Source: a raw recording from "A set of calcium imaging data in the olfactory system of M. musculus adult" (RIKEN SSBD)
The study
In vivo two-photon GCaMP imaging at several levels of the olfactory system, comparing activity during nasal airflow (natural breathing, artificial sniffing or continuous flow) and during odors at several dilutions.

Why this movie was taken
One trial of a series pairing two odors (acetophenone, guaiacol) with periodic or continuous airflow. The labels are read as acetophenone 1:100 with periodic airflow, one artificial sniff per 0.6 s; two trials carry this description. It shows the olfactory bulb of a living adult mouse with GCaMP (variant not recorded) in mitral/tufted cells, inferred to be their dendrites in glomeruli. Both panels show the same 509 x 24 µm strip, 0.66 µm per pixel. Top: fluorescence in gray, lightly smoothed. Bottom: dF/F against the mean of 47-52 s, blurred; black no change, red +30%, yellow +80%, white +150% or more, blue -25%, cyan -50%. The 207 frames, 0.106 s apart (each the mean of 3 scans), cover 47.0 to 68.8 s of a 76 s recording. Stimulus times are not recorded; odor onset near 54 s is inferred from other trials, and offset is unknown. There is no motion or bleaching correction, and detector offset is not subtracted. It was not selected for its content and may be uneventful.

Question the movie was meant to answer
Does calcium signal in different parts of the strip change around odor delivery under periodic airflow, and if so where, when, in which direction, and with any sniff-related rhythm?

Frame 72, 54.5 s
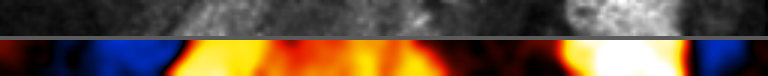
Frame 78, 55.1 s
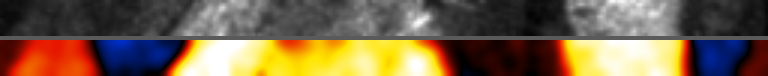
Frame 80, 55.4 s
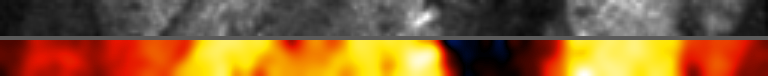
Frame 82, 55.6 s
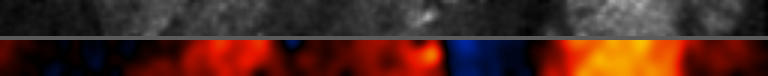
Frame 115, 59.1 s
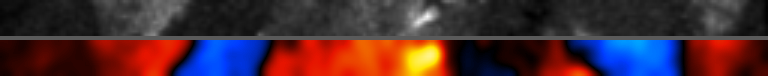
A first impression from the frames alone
Two of the strongest acetophenone responders fall silent within 2 s while their neighbours keep bursting, and stay below baseline long after the probable end of odor. Seen: both glomeruli rise by about 100-150% or more at 54.5-55.1 s. They cross below their baseline means at about 56.1-56.2 s, then sit at about -25 to -35% with only 2-3% rhythm, while mid-strip tufts between them burst to about 120% every 0.6 s. This level is deeper than their pre-odor sniff troughs, so they lost ongoing and airflow-paced drive as well as odor drive. Sharp borders, cycling neighbours and later recovery of one of them argue against bleaching and general movement. Depolarization block of sensory neurons at high concentration has been proposed elsewhere [PMC6045664]. Whether that, receptor adaptation, presynaptic inhibition or depolarization block of the mitral/tufted cells acts here is inference.

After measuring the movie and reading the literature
Strong odor silences two of its best-responding glomeruli
In all three trials with concentrated acetophenone (one mouse and imaging strip, as far as the record shows), two glomeruli of the mouse olfactory bulb that first respond very strongly fall below their resting brightness within about 1.6 to 3.4 seconds, during the odor, and stay there for seconds after it ends, while a neighbouring region keeps bursting with every odor pulse.

Each glomerulus collects sensory axons of one receptor type and drives mitral/tufted dendrites. Strongly driven glomeruli would be expected to respond for as long as odor lasts. In this strip two do not.

At acetophenone onset F1 and F2 rise by about 390% and 335%. They cross baseline at 56.1 and 56.2 s, during the odor, and settle at about -60%, with a sniff rhythm near noise. Mid keeps bursting, and the adjacent left territory keeps its airflow rhythm. Post-odor silence occurs in 6 of 6 glomerulus-trials with acetophenone, over every pixel of the two territories, and in neither glomerulus during guaiacol. The speed is less uniform than first written: 4 of 6 cross within 2 s, the slowest after 3.4 s. These are two glomeruli and three trials, apparently from one animal.

Frame averaging, the excerpt and the baseline window do not explain a loss limited to two territories. Registration, neighbours and trial-to-trial baseline argue against movement and bleaching. The depth in percent does depend on unknown offset.

The cause is untested. A failing sensory input is my best inference (about 60%), with depolarization block in particular at about 25%. It fits the common floor, the loss of tonic signal under continuous flow and the pulse-by-pulse run-down of F1 in trial 50. Lateral inhibition from mid fits poorly, since guaiacol drives mid equally and leaves F1 near baseline, though it does halve F1's rhythm.

Some measurements speak against a simple overload story. Across 28 responding cases peak size does not predict silence (Spearman 0.08), and mid exceeds 400% in some trials without stopping. F2's absolute peak is similar under guaiacol. What separates the silenced cases is that they do not fall back after the first response: lowest value +1.9 or more in 6 of 6, at most +0.86 in 22 of 22 others. This was seen post hoc. Undershoots also follow odor offset in mid under continuous flow, and the far-left and right territories lose part of their airflow rhythm after acetophenone.

F2 returns in large sniff bursts in 2 of 2 periodic trials and without bursts in the one continuous trial; F1 never returns here. Release from block as odor clears is one reading, rebound another.

Known work comes close. High concentration makes glomerular glutamate input strongly adapting (PMC8059884), and habituation is peripheral (PMC4585128), as Lecoq 2009, not open, reported for fast adaptation. What remains is the completeness and persistence, and loss of airflow-paced signal. The source paper was not available and may show it.

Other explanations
Lateral inhibition: from mid, about 7%. Against: guaiacol drives mid similarly (+1.59 vs +1.44), yet F1 falls only to -0.14 (F1's rhythm does fall by about half, SD 0.113 to 0.062, so some inhibition is present); F1 and F2 stay silent in trial 50 after mid stops. From glomeruli outside the strip: about 10%, untestable.

Intraglomerular or presynaptic inhibition: about 10%; could help to start it, but would have to last for seconds with no visible activity.

M/T after-hyperpolarisation: about 10%. For: undershoots are common. Mid falls below its troughs after odor in all 3 continuous-flow trials (84-93% of pixels), F2 after guaiacol in part (1, 58, 21%). Against: those start at odor off and not during odor.

M/T depolarization block: about 3%; dendritic calcium should stay high (inference).

Imaging artefact: below 3%. Bleaching, drift, focus and motion do not fit borders, neighbours, trial recovery. Averaging: 0.106 s frames give about 6 samples per sniff and cannot abolish a 0.6 s rhythm in two territories only. The 47-52 s baseline is stable, so the excerpt does not create the drop. Unsubtracted or clipped offset changes the percentage, not its sign or order against pre-odor troughs; smoothing could blur borders only.

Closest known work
Nearest opened: PMC8059884, glutamate imaging on M/T dendrites. Same: at higher concentration, persistent inhalation-driven transients become highly adapting; biphasic responses occur (3.5% of pairs, glutamate); M/T suppression nearly always goes with reduced glutamate. Left as new: full loss of airflow-paced and tonic signal in two glomeruli, reproducibly outlasting odor by seconds (not found in passages read).

PMC4585128 (opened): habituation after 30 s odor, nerve stimulation intact, so peripheral; partial and slower. It summarises Lecoq 2009 (PMC6666444, 'Peripheral adaptation codes for high odor concentration in glomeruli'), which is probably closest but not open.

PMC7198493 (opened): receptor neurons silenced after burst firing, by sustained depolarization, to odor and mechanical stimulation; in OMP knockouts, while het neurons keep firing.

PMC11908152 (opened): M/T glomeruli whose response shrinks at high concentration; attributed to inhibition and explicitly not rapid adaptation.

PMC6045664 (opened): discusses Na+ channel inactivation through Ano2 at high odor; plausibility only.

PMC5890244 (opened): M72 output to acetophenone and other ligands; no such silencing in passages read.

PMC6597857 (opened): inhalation-linked suppression in M/T cells, phasic and rare.

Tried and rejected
Rejected: bleaching, drift, repeated frames; need for sniff-paced airflow (present in continuous trial 50). Disfavoured: inhibition from mid (guaiacol control). Tested and failed: drive size as predictor of silence, so the earlier dose-like argument from guaiacol is dropped. Loss of airflow rhythm is not confined to F1 and F2: after acetophenone the far-left territory drops from SD 0.235 to 0.072 and R from 0.246 to 0.145 in trial 52, similarly in 51, though neither falls below its troughs. A check failed and was rerun as a check.

